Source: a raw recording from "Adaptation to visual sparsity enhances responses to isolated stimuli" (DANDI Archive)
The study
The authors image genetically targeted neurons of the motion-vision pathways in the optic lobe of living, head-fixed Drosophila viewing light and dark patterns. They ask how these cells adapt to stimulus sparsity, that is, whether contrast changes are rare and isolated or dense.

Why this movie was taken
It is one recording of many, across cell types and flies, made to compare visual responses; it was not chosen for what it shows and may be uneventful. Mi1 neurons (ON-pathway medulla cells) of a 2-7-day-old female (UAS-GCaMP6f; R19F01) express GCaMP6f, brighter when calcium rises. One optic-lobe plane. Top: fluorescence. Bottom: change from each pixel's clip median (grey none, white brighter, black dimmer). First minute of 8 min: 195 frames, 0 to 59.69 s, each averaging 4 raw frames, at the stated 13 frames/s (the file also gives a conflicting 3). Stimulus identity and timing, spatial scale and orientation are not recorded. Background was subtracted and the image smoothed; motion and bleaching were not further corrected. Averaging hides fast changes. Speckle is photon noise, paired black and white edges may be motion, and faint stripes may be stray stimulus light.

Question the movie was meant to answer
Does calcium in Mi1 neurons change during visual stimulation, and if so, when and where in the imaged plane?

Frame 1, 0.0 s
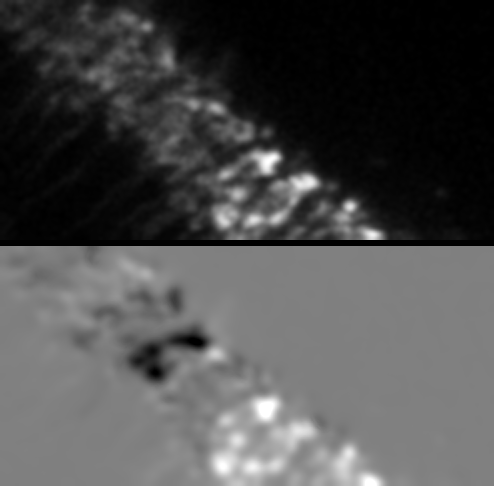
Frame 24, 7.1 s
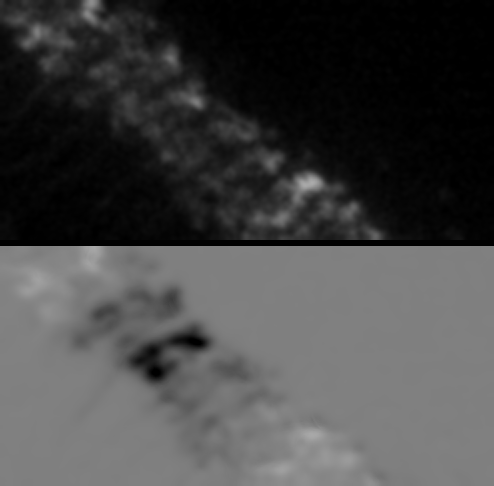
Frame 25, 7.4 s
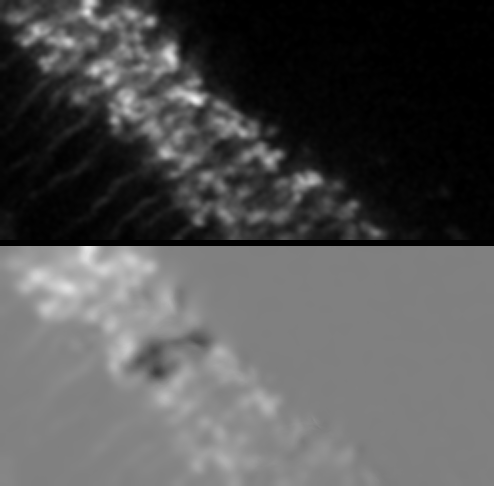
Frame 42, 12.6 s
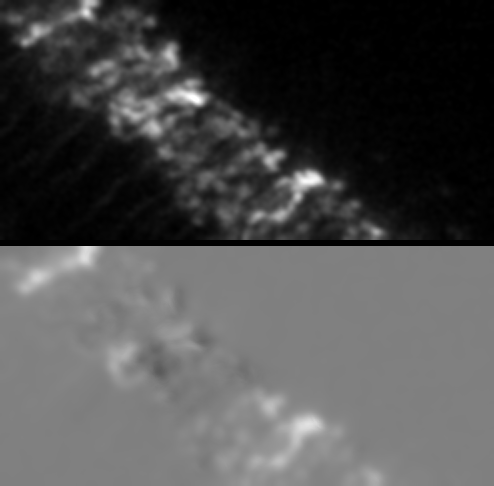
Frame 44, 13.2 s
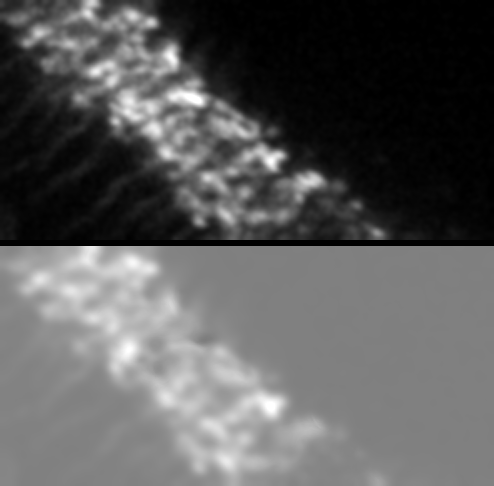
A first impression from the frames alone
One column-like strip changes from low to persistently high signal, then fades. The strip is far below its median at 0.0-7.1 s, reaches it around 12 s, and is the brightest structure between sweeps from about 16 s, before dipping below its median late in the minute. Neighbours return to low levels each time. A slow change in one column over tens of seconds is not explained by fast ON responses. Candidates are steady local light, a change in that cell's resting potential or calcium handling, or a focal shift bringing another arbor into the plane. Early drift and the softer frames at 6.8-7.1 s keep the last option serious.

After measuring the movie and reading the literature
One visual column stays bright for most of a minute
In one fly's visual system, one column-like strip of motion-pathway cells slowly grew bright and stayed so for more than 40 seconds, answering passing stimuli less than its neighbours did, though a small change in focus has not been ruled out.

First what limits this: it is one strip in one fly, with no reference colour, z-stack or stimulus log, and only the first of eight minutes. The strip's signal partly follows residual image shift (slow r 0.59 and -0.73; detrended 0.32 and -0.49), and its fine pattern at the 7.4 s step matches its later pattern only at r=0.81 while two neighbouring regions reach 0.96. A local change of focus is therefore not excluded.

Mi1 cells repeat once per column and report local brightening. The whole layer dims at 5-7 s, steps up at 7.4 s, then brightens every six seconds or so, as a passing stimulus would produce (stimulus inferred). One strip falls with its neighbours after the step, then climbs, reaching nearly four times its dim level by 16-19 s, and stays the brightest structure between sweeps, easing after 45 s. The observation is confirmed. Two corrections: the early 'low' state is largely a display effect of a high median, and the lower-right and upper-left ends also drift slowly.

Evidence for calcium: a fibre leading from the strip rises and falls with it (r=0.80 for its contrast, 0.82 allowing drift), and was already visible at the step, but paths 32-34 px away also correlate at 0.63-0.71. Neighbours' patterns and layer sharpness are stable. The strip's sweep response relative to its neighbour fell below the step value in 8 of 8 sweeps against the right side and 7 of 8 against the left. Clipping does not explain this. Ten of 14 position bins peak at a similar multiple of the dim level, which would suit a ceiling on the signal. But among the eight sweeps base does not significantly predict response (rho -0.52, p 0.18; -0.14, p 0.74), similar bases gave ratios of 0.84 early and 0.51 late, and an arbor swapped by focus, or a different response to step and sweep, could do the same. The ceiling is an inference.

Cause is untested. Mi1 is reported to hold a plateau in steady light (PMC13211874), so local static light is the plainest calcium account; an intrinsic change of one cell is possible.

Processing: averaging four frames (0.3 s) cannot create a change lasting tens of seconds. Median subtraction exaggerates the early darkness, not the raw rise. A single optical plane can turn a small shift into brightness, and the one-minute excerpt, starting at the recording's start when tissue settles, favours catching this.

None of five other movies, two of them Mi1, shows such a strip, under other stimuli. The source paper could not be read beyond its abstract.

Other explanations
1. Focus or tissue shift replacing one arbor by a brighter, less responsive one: about 30% as main cause. For: 2-3 half-size px drift in the first 7 s; slow strip signal vs shift r 0.59 (y) and -0.73 (x) from f46 on, 0.51 and -0.47 during the rise; after detrending still 0.32 and -0.49, so my frame-difference result (0.07, -0.03) is not a clean exclusion; strip pattern at the step matches mid only r=0.81 and at 8-10 s 0.82, while neighbours' step pattern matches their late sweeps at 0.96; strip rises to 0.93-0.97 by f43-45. A replaced arbor would also explain the smaller sweep response. Against: neighbours and sharpness stable; the fibre is already visible at the step; most of the rise (f29-42) has only about 1-2 px of further shift. Two cells in the ROI, one of them rising, would also change the pattern.
2. Steady local light, or slow eye/retinal movement across a static border: about 40%. For: Mi1 plateau to steady light is published (PMC13211874); several columns are raised. Against: slow climb over about 5 s after the step while neighbours fall. No log to test it.
3. Intrinsic depolarisation, calcium handling or damage in one cell: about 25%. For: sharp border and fibre. Against: other sites also change slowly.
4. Bleaching, stray light, display clipping: under 3%; a local rise is not bleaching, and clipping was tested.
5. Weak sweep stimulus or sweep adaptation at this site as the reason for small responses: about 30% for that sub-result only; the hysteresis across sweeps fits it.

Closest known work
Nearest: PMC13211874 (opened, passages): Mi1 GCaMP6f has a transient then a sustained plateau to full-field light, back to baseline at light off. Same cell, indicator and sustained signal; left as new is a rise over seconds confined to one strip while neighbours fall, in 1 fly, cause unknown. PMC8967382 (opened, passages): L1, the main Mi1 input, has a sustained component that falls with luminance; a route for steady drive, no single-column drift in the passages. PMC8371135 (opened, passages): baseline fluorescence sets the range of detectable calcium changes; same principle as a ceiling, other cells. PMC7485980 (opened, passages): serotonin raises L2 calcium gradually; other cell, not columns. PMC6079023 (opened, passages): Mi1 calcium falls on L1 activation; no slow column change in the passages.

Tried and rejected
Rejected: bleaching, stray light, display clipping as cause of the reduced response, layer-wide defocus. Not rejected after the added test: local focus/tissue shift. Withdrawn: that focus could only scale or add to the response; that base predicts response sweep by sweep; that jitter leaves the signal untouched. The relative-to-layer slow-range metric is indecisive, with maxima at layer edges and inflation by motion and stimulus. Left-end pattern correlation is too low for a focus control. Two scripts failed and were rerun. Searches on state modulation and slow Mi1 baselines found nothing direct.

